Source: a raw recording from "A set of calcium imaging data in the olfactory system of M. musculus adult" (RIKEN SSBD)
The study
In vivo two-photon GCaMP imaging of sensory neurons, their glomerular axon terminals, and mitral/tufted cells in adult mice, comparing activity during nasal airflow (natural breathing, artificial sniffing or continuous flow) and during odors at several dilutions.

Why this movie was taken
One trial of a series pairing odors with periodic or continuous airflow. Here: odor 1:100, continuous airflow instead of sniff pulses (inferred from label); the odor itself may be pulsed. Filmed: living olfactory bulb, mitral/tufted cells (dendrites in glomeruli, inferred). GCaMP (variant unrecorded) brightens when calcium rises. Both panels show the same 509 x 24 µm strip. Top: gray fluorescence. Bottom: dF/F against the 47-52 s mean, blurred: black no change, red +30%, yellow +80%, white +150% or more, blue -25%, cyan -50%. 207 frames, 0.106 s apart, each averaging 3 scans, cover 47.0-68.8 s of a 76 s recording. Stimulus times are unrecorded; onset near 54 s is inferred from other trials' signals. No motion or bleaching correction. It may be uneventful.

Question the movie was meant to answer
Does calcium signal in the strip change around odor presentation under continuous airflow, and if so when, where and in which direction?

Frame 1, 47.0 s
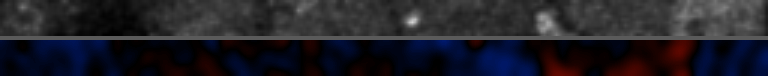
Mitral and tufted cells, the output neurons of the olfactory bulb, probably make up most of this strip. Each normally sends a primary dendrite into one glomerulus, where axons of sensory neurons sharing one odorant receptor release glutamate onto it. Spikes and synaptic input admit calcium, which brightens GCaMP, while periglomerular and granule interneurons release GABA that can push the same cells below resting activity. Odor can therefore raise calcium in some glomeruli and lower it in others.

In other work, sensory neurons also respond to the mechanical force of airflow, and sniffing gives their input a rhythm. Continuous flow removes the imposed sniff pulses, so this trial asks what the odor alone adds, or subtracts, on a steady airflow background.

At 47.0 s, inside the baseline window, the tissue appears to be at rest. Resting GCaMP fluorescence is diffuse, as expected of dendritic neuropil, with two compact bright structures that could be somata or thick dendrites, and a brighter zone at one end that may be part of a glomerulus. Calcium sits slightly above the baseline mean in the stretch beside the larger bright structure and slightly below it in the neighbouring stretch. These weak departures could be spontaneous activity, but one frame cannot separate that from photon noise or slight brain movement.

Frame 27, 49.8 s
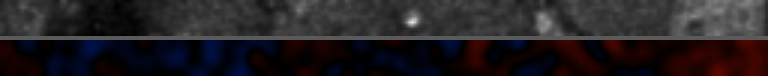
The output neurons stay at rest through this interval, with no sustained calcium rise or fall before the expected odor onset. Departures from baseline are weak, change sign and place within about half a second, and leave the smaller compact structure almost unchanged. Any steady drive from the airflow is already part of this baseline, so it would not show as a change.

The larger bright structure goes from above baseline at 47.4 s to below it by 48.4 s, but its slanting extension also disappears as it dims. That is more likely a process slipping slightly out of the focal plane with brain movement than calcium falling, which also weakens the earlier reading of raised calcium beside it.

The putative glomerular zone ends weakly above baseline, as it briefly was at 47.4 s. Spontaneous synaptic input could do this, but so could movement. Rounded dark spots within it are probably unlabelled juxtaglomerular cell bodies.

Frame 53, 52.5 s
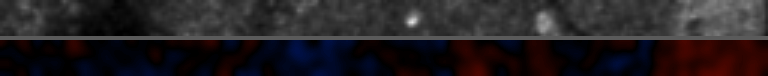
The output neurons are still at rest, with no sustained change in calcium before the expected odor onset. The putative glomerular zone fluctuates most: it is above baseline at 50.2 s, below at 50.7 s, clearly above at 51.6 s, below at 52.1 s and weakly above again at 52.5 s, swings of up to about 10%. These reversals mean the rise noted at 49.8 s was not the start of a response.

Synchronized synaptic input could make a whole glomerular tuft fluctuate together, perhaps with the animal's own breathing. Slight movement remains possible, but nothing here reports it: the larger bright structure's slanting extension returns at 50.7 s, when the zone is low, and is lost again by 51.6 s, when the zone is high, so the two do not share one cause. That return does support the earlier focal-shift reading for the extension itself.

The weak rise in the neuropil between the two compact structures at 51.6 s has mostly faded by 52.5 s. An odor response would have to outlast and exceed these fluctuations.

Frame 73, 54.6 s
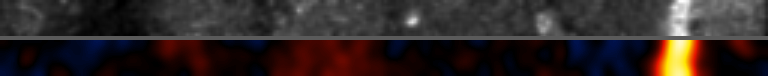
Part of the output-neuron population now responds strongly: calcium surges in a band roughly 17-20 µm wide at the inner edge of the putative glomerular zone. The band is near baseline at 53.9 s and only about 15-20% above it from 54.3 to 54.5 s, not far beyond its own brief rise at 53.1 s, then jumps to about 100% within a single frame by 54.6 s. That jump far exceeds earlier fluctuations and fits the inferred odor onset; the small rise before it could be the first odor or spontaneous activity. Movement is an unlikely cause, because the unlabelled cell body and both compact structures hardly change.

Odor-driven sensory axons are probably releasing glutamate here, with the resulting depolarization and spikes admitting calcium through voltage-gated channels and NMDA receptors. The band looks too wide for a single dendrite, so it may be a bundle or the edge of a tuft.

The adjoining zone swings below baseline at 53.6 s but is near it at 54.6 s, so the band probably belongs to a different glomerulus. A rise of about 15% between the two compact structures at 54.1 s lasts only about 0.3 s, within the spontaneous flicker.

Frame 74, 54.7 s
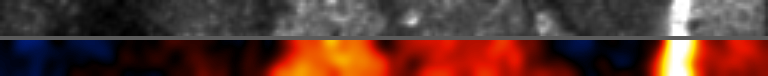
The odor response is now spreading to more of the output-neuron population, with calcium rising in separate regions within about 0.1 s. Two neighbouring neuropil patches, about 75 and 90 µm wide and split by a narrow gap, reach roughly 40-60% and 30% above baseline, while the first band climbs to 150% or more. Slight movement cannot easily explain rises this large and sharply bounded.

The patches are about the size of mouse glomeruli, so they are probably dendritic tufts of two glomeruli with different receptors. The band's earlier start could reflect a more sensitive receptor or faster local excitation. Near-simultaneous recruitment at a distance favours shared odor input over a local spontaneous burst. The stretch between the larger compact structure and the band stays near or slightly below baseline, so activation is selective, but inhibition is not shown.

The weak rise in the stronger patch at 54.6 s, which I dismissed as flicker, was probably its response beginning. The zone beyond the band also rises about 30%, weakening my case for two glomeruli there.

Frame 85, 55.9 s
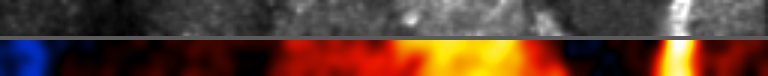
The odor response has reached a high level and pulses strongly, with a balance that differs between glomeruli. Both patches peak at about 54.9-55.0 s, and the second, slower patch overtakes its neighbour, near 130% above baseline against 90%. Both fall by 55.3 s, peak again fully at 55.6 s (about 150% and 75%) and fall by 55.9 s to about 75% and 20-25%. This different balance supports two tufts with different receptor input. The first band stays strongly active while declining slightly from its peak.

The zone beyond the band rises and falls with the tufts, so they probably share a rhythmic drive. The 0.6 s interval equals the artificial-sniff interval of this series, and no such beat was present before odor. Odor pulsed at that pace, each pulse releasing a burst of glutamate, is therefore more likely than breathing or brain movement.

At the opposite end, a weakly fluorescent region containing a ring-like outline starts to dim at about 54.8 s and sits roughly 15-20% below baseline from 55.0 s, without pulsing. Interneuron GABA suppressing tonic activity probably explains this, since the same region dims in a repeat trial. The stretch beside the band remains near baseline.

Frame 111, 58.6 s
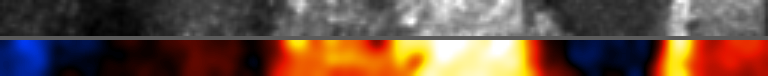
The odor response is sustained as a regular train of pulses. Both glomerular tufts peak at about 56.2, 56.7, 57.4, 58.0 and 58.5 s, one pulse every 0.6 s, with a trough between each pair. The stronger tuft swings between nearly 150% above baseline and 75-90%; the weaker one between about 60-70% and 20-25%. The zone beyond the first band pulses in step, between about 10% and 40%. Such regular timing, at the series' artificial-sniff interval, points to odor arriving in pulses. In other work, mitral and tufted cells follow odor pulsed at 2 Hz (PMC9145232), slightly faster than this.

The first band pulses too, slightly ahead of the tufts, while its peaks sink from about 135% to 110% and its troughs from about 110% to 70%. Receptor adaptation, synaptic depression or growing inhibition could cause this.

The smaller compact structure rises less than the surrounding tuft, so it may belong to a weakly driven cell.

The dim end region stays about 15-20% below baseline throughout these pulses, making sustained suppression more plausible. The stretch beside the band sits only a few percent below baseline, too little to establish lateral inhibition.

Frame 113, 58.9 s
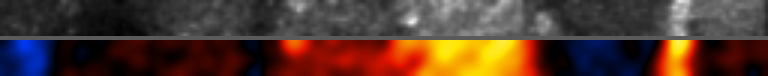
The odor response continues, and all the active output neurons drop together into the trough between two pulses. Within about 0.2 s the stronger tuft falls from about 135% to 75% above baseline, the weaker from about 50% to 20%, the end zone from about 30% to 5%, and the first band from about 90% to 65%. The band was already past its peak at 58.5 s, because it runs slightly ahead of the tufts.

Glutamate release probably pauses between odor pulses, perhaps with feedback inhibition shortening each burst, and calcium is cleared until the next pulse. Similar falls have followed every peak about 0.6 s apart since odor onset, so movement is an unnecessary explanation: it would have to keep the same beat, begin with odor and affect only the responding regions.

The suppressed end region stays about 15-20% below baseline and the stretch beside the band slightly below it, so neither follows the swing.

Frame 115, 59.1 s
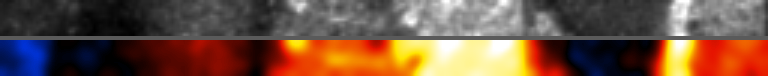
The odor response rebounds within about 0.2 s across the active output neurons, as the next pulse arrives. The stronger tuft climbs from about 75% to 130% above baseline, the weaker from 20% to about 50%, the end zone from about 5% to 40%, and the first band from 65% to about 110%. The rise comes at the 0.6 s interval kept since odor onset.

A new burst of glutamate from sensory axons, probably driven by a fresh odor pulse, explains this well, because distant regions with separate dendrites rise together and only where the odor was already exciting cells. GCaMP can follow rising calcium this quickly. The band is already at its peak while the stronger tuft is still climbing, so its lead persists. It recovers on every pulse, yet its peaks remain below the first ones, so gradual adaptation is still possible.

The suppressed end region stays about 15-20% below baseline and the stretch beside the band slightly below it, so the surge remains selective.

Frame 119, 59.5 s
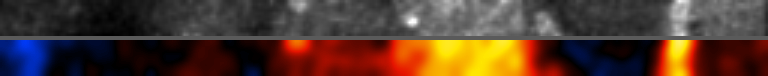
The odor response completes another pulse. The output neurons of the stronger tuft peak near 150% at 59.2 s, then fall to about 75% by 59.5 s. The weaker tuft drops from about 60% to 20%, the end zone from about 35% to 10%, and the first band from about 110% to 75%.

This trough follows the one at 58.9 s by roughly 0.6 s, the spacing held by the preceding peaks and troughs. Breathing is a poor explanation: the end zone's swings before odor were slower and irregular, and no tuft kept this beat then. In the matched trial with imposed sniffs the tufts pulse at the same 0.6 s interval. Odor pulsed at that pace on top of steady airflow is therefore the likeliest source, although the stimulus record is missing.

The first band keeps peaking near 110%, so its early decline has largely levelled off. The suppressed end region stays about 15-20% below baseline.

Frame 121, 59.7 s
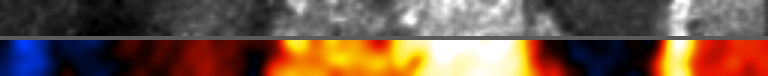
The odor response surges again: output neurons in both glomerular tufts regain high calcium signal within about 0.2 s. The stronger tuft climbs from about 75% to nearly 145% above baseline, the weaker from 20% to roughly 60%, the end zone from 10% to about 30%, and the first band from about 75% to 115%. This peak comes about 0.5-0.6 s after the one at 59.2 s, so the pulse train keeps time.

Renewed glutamate release, probably from another odor pulse, fits this shared rise best. The larger compact structure fades and loses some of its shape while the tufts brighten, so returning focus cannot explain the surge.

A small process at the weaker tuft's outer edge, near 50% even in the trough, pulses less deeply than the tuft around it and may belong to a more strongly driven cell. The suppressed end region stays about 15-20% below baseline.

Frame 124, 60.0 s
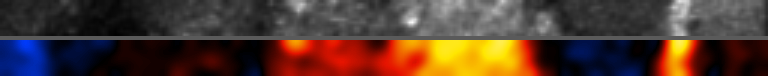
The odor response falls into another trough, as calcium signal drops across all the active output neurons. The stronger tuft goes from above 140% to about 75% over baseline, the weaker from 60% to about 20-25%, the end zone from 30% to near 5%, and the first band from about 115% to 65%. This trough comes about 0.5-0.6 s after the last, so the rhythm persists.

A pause in shared excitation between odor pulses, with or without a burst of feedback inhibition, explains this drop in separate regions. The weaker tuft loses relatively more than the stronger one, as in earlier troughs, so each tuft keeps its own pulse depth under the shared beat.

The small process at the weaker tuft's outer edge stays near 50%, supporting a more strongly driven cell. The suppressed end region stays about 15-20% below baseline and the stretch beside the band slightly below it; uniform dimming therefore cannot explain the drop.

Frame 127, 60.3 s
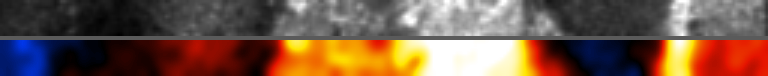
The odor response surges again, as calcium signal climbs across the active output neurons after holding low until 60.1 s. By 60.3 s the stronger tuft rises from about 75% to nearly 150% over baseline, the weaker from 20% to about 60%, the end zone from near 5% to 30%, and the first band from about 65% to 110%. This peak comes about 0.6 s after the last, so the rhythm continues with undiminished strength in the tufts.

The larger compact structure's slanting extension is back by 60.1 s, while both tufts are still low, and changes little as they brighten. Returning focus therefore explains the surge poorly, and renewed glutamate release, probably from a further odor pulse, explains it better.

A dim neuropil patch outside the weaker tuft rises by roughly 10-15%, slightly before the tufts peak. It has risen by about that much on each earlier pulse, so it probably holds weakly driven dendrites. The suppressed end region stays about 15-20% below baseline.

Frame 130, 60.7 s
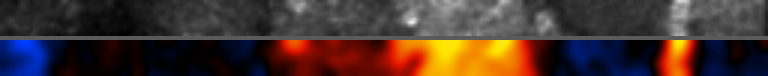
The odor response sinks into another trough, with calcium signal falling across all the active output neurons at about the pace of earlier falls. The stronger tuft goes from nearly 150% to about 65% over baseline, the weaker from 60% to 15%, and the first band from about 110% to 50%. This low comes about 0.6 s after the last, so the rhythm still holds, but it is slightly deeper than its predecessors.

Waning excitation between odor pulses, aided by feedback inhibition, could produce this shared decline. The end zone ends at about baseline, having pulsed with the tufts throughout, so it too carries an odor response, only weaker.

The dim patch outside the weaker tuft returns to baseline, as between earlier pulses. The opposite end region remains suppressed, about 15-20% below baseline, without following the swing.

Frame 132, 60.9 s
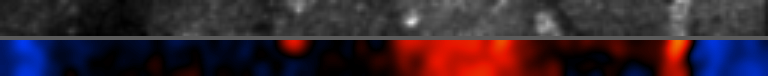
The odor response is collapsing below all its recent troughs, so the output neurons are probably losing their excitatory drive. The stronger tuft falls from about 65% to 30% above baseline within 0.2 s, the weaker tuft from 15% to baseline, and the first band from about 50% to 25%, though its brightest part is still near 50%. The 0.6 s rhythm predicted a new rise by now, and none has come. The odor pulses ending would explain this most simply; growing inhibition is possible, though whether the silence lasts is not yet known.

The end zone sinks to about -15%. Inhibition or loss of ongoing input could cause that; this zone also dipped before odor, but less deeply.

The stretch beside the band instead rises from slightly below baseline to slightly above. Release from lateral inhibition as neighbours quieten would fit, but the shift is still close to flicker. The small process at the weaker tuft's edge still holds about 20-40%, and the suppressed end region stays about 15-20% below baseline.

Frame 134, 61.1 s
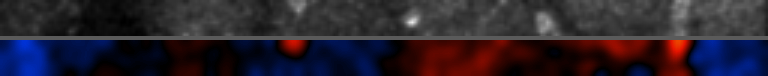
The output neurons keep losing calcium, so the odor response now looks close to over rather than caught in another trough. The stronger tuft sinks from about 30% to 10% above baseline, and the first band to about 15-20%, higher in its brightest part. No surge has come, more than 0.7 s after the last peak. Both compact structures stay recognizable, so a focal shift explains this poorly. Glutamate release has probably stopped or been outweighed by inhibition, leaving GCaMP to decay. The stronger tuft loses about a third of its remaining signal every 0.1 s, so GCaMP here is fast enough to have produced the earlier troughs without movement.

The weaker tuft slips slightly below baseline, as inhibition outlasting excitation could cause.

The stretch beside the band continues its opposite course, averaging 5-10% above baseline and reaching about 20% in part. Release from lateral inhibition or a delayed response would fit, especially as a repeat trial with the same odor shows a larger rise there at odor end.

The small process at the weaker tuft's edge holds about 20-30%. The suppressed end region stays about 15-20% below baseline, so its suppression outlasts the neighbours' excitation.

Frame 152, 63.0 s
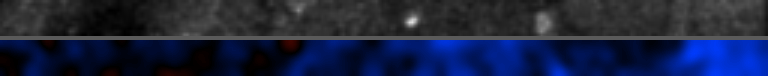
The odor response has ended, and output neurons that were excited now mostly sit below resting calcium. The stronger tuft reaches baseline by 61.3 s and lies about 10-15% below it by 63.0 s. The first band decays more slowly, reaching baseline between about 61.6 and 62.1 s in its different parts, while the small process at the weaker tuft's edge still holds near 5-10%. No surge returns in the tufts, so excitatory drive has probably ceased.

Afterhyperpolarization, lingering GABA release or reduced tonic input could cause the undershoot. In repeat trials with this odor the same tuft ends 8-11% low, so slow focal drift is a weaker explanation. The end zone swings between about -10 and -20%.

The suppressed region at the opposite end returns to about -5% by 62.7 s. Recovery after odor favors real odor-linked suppression over bleaching or drift. In other work, about a third of mitral and tufted cells show odor-evoked suppression (reviewed in PMC6597857).

The rise beside the band has gone by 61.5 s. Brief and weak here, it is larger and longer in a repeat trial, so a real off-response or release from inhibition remains plausible.

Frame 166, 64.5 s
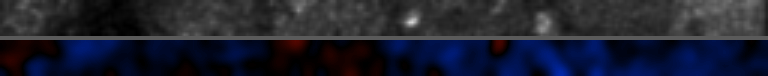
The output neurons stay quiet after the odor, and the stronger tuft's undershoot becomes briefly shallower. It moves from about 13% below baseline to roughly 5% below by 64.5 s, and the weaker tuft returns to about baseline. Waning GABA release or recovery from afterhyperpolarization would fit this, but the shifts are small. No surge returns, so the odor-period rhythm of the tufts has not outlasted their excitation.

The end zone changes most, but reversibly: near -7% at 63.5 s, about -20 to -25% at 64.0 s and near -4% by 64.5 s. These swings are nearly 1 s apart, slower than the odor pulses. They stay confined to this zone and the adjoining band site, and the larger compact structure does not shift with them. Fluctuating synaptic input to one glomerulus, perhaps paced by the animal's own breathing, is therefore plausible, although local movement cannot be excluded.

The small process at the weaker tuft's edge remains near 5%. The formerly suppressed region stays within about 5% of baseline, so its recovery holds.

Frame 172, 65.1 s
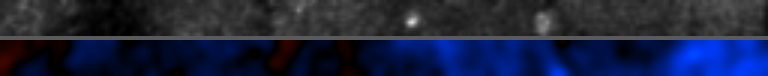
The output neurons remain quiet, with no renewed excitation, while the end zone makes another downward swing. It falls from about 5% to 13% below baseline between 64.6 and 64.7 s, then reaches roughly -20% by 65.1 s. The site of the first band dims with it, to about -15%. The interval since the last low is again about 1 s, so this looks like the same slow fluctuation, from varying input or local movement.

The stronger tuft also slips back, from about -5% to -12%, so its undershoot is not steadily recovering. Slow afterhyperpolarization, lingering inhibition or low tonic drive is possible; the shared timing with the end zone could mean a common influence, but one swing is too little to show it.

The weaker tuft stays near baseline and the small process at its edge weakly above. The formerly suppressed region is at or just above baseline, so its suppression has ended.

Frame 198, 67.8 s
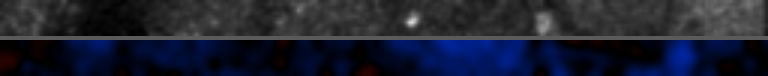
The output neurons stay quiet after odor, with no renewed surge, but the two sites that responded most strongly remain below resting calcium. The stronger tuft holds about 10-15% below baseline almost throughout. The end zone meanwhile swings repeatedly between about -20% and -8%, roughly every 0.9 s, then nears baseline by 67.8 s, when the first band's site beside it is still near -10 to -15%.

The end zone's pace differs from the 0.6 s odor pulses, so it probably reflects another rhythm, such as the animal's own breathing acting on input or tissue. The stronger tuft does not follow these swings, which weakens the case for a common influence raised at 65.1 s. Uniform bleaching also fits poorly, because the weaker tuft stays near baseline, apart from a brief rise of about 5% at 67.5 s. Activity-dependent afterhyperpolarization, lingering inhibition or reduced tonic input is more plausible for the undershoot.

The formerly suppressed region lies at or slightly above baseline, up to about 7% at 66.3 s, so it has recovered.

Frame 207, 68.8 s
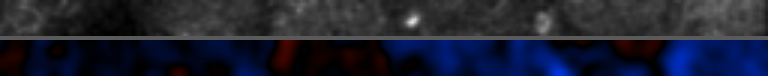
The output neurons remain quiet to the end, with no renewed odor-like surge, and the stronger tuft still sits about 7-12% below resting calcium. That undershoot is now more than 5 s old, which makes slow afterhyperpolarization or reduced tonic input more plausible than GABA released during the odor. Local drift is less likely, because the same tuft ends low in repeat trials with this odor and only about half as low after the other odor, which excites it less.

The end zone makes another reversible swing, dropping from near baseline to about -20% at 68.2-68.4 s, recovering by 68.6 s and dipping again, still slower than the odor pulses. The first band's site stays at about -15%, and the weaker tuft ends at baseline.

Overall, two glomerular tufts, the first band and, more weakly, the end zone show secure excitation, pulsing every 0.6 s, from about 54.6 to 61 s under continuous airflow, while the region at the opposite end is suppressed. The meaning of the late undershoot and of the end zone's slow swings remains less certain.

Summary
Mitral and tufted cells, the likely source of this signal, receive glutamate from odor-sensing axons in glomeruli, while local interneurons release GABA that can restrain them. From 47.0 to about 54 s, under presumed steady airflow, these neurons showed only weak, reversible fluctuations. Calcium surged in a narrow band by 54.6 s, after a small rise from 54.3 s. By 54.7 s two neighbouring regions, probably tufts of separate glomeruli, had joined it. The stronger tuft and the band reached about 150% above baseline, the weaker tuft 60-90%. Excitation lasted about 6.5 s as ten regular pulses, one every 0.6 s, while a region at the opposite end was suppressed. It collapsed from 60.7 s, with the stronger tuft reaching baseline by 61.3 s and the band by about 62 s. The stronger tuft then stayed mostly 5-15% below baseline to 68.8 s, probably through afterhyperpolarization or low tonic drive.

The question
Calcium clearly changes around odor. It rises in the band and both tufts by 54.7 s, pulses through 60.3 s and is largely gone by 61.1 s; the end zone pulses with them, more weakly. The response is selective, because the stretch beside the band stays near baseline, and the opposite end falls by about 15-20% from 54.8 s. A repeat trial shows the same places, order and directions, so odor is the likely cause although stimulus times are unrecorded. In the matched trial with imposed sniffs, several regions follow each sniff before odor; here that beat is absent before and after odor, as steady airflow predicts. The tufts pulse similarly during odor in both. The band is the main difference: it averages about 100% here and 90% in the repeat, but about 35% with sniffs, where it fades early. One sniff trial cannot prove that airflow caused this.

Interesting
1. The tufts pulse every 0.6 s during odor without a beat before or after it. The same interval recurs in all six trials compared, with two odors and both airflows, so pulsed odor delivery is far likelier than breathing, movement or intrinsic bursting. In other work these cells follow odor pulsed at 2 Hz (PMC9145232). Recording odor concentration and airflow in the nose would separate odor pulses from pressure pulses.

2. The opposite end dims during odor and recovers to about -5% by 62.7 s. Its faint ring-like outline dims and returns in place. It dims in every trial compared, and with imposed sniffs it follows each sniff before odor, a modulation the odor reduces. Odor-driven inhibition of airflow-responsive cells is likely; its pathway is unknown, and local GABA-receptor block would test it.

3. Activity outlasts the tufts in the band and in a small process at the weaker tuft's edge, which stays about 20-30% up at 61.1 s. The difference is fairly secure. Prolonged firing, slower calcium clearance or different cell types could explain it; sparse labelling with electrical recording would distinguish them.

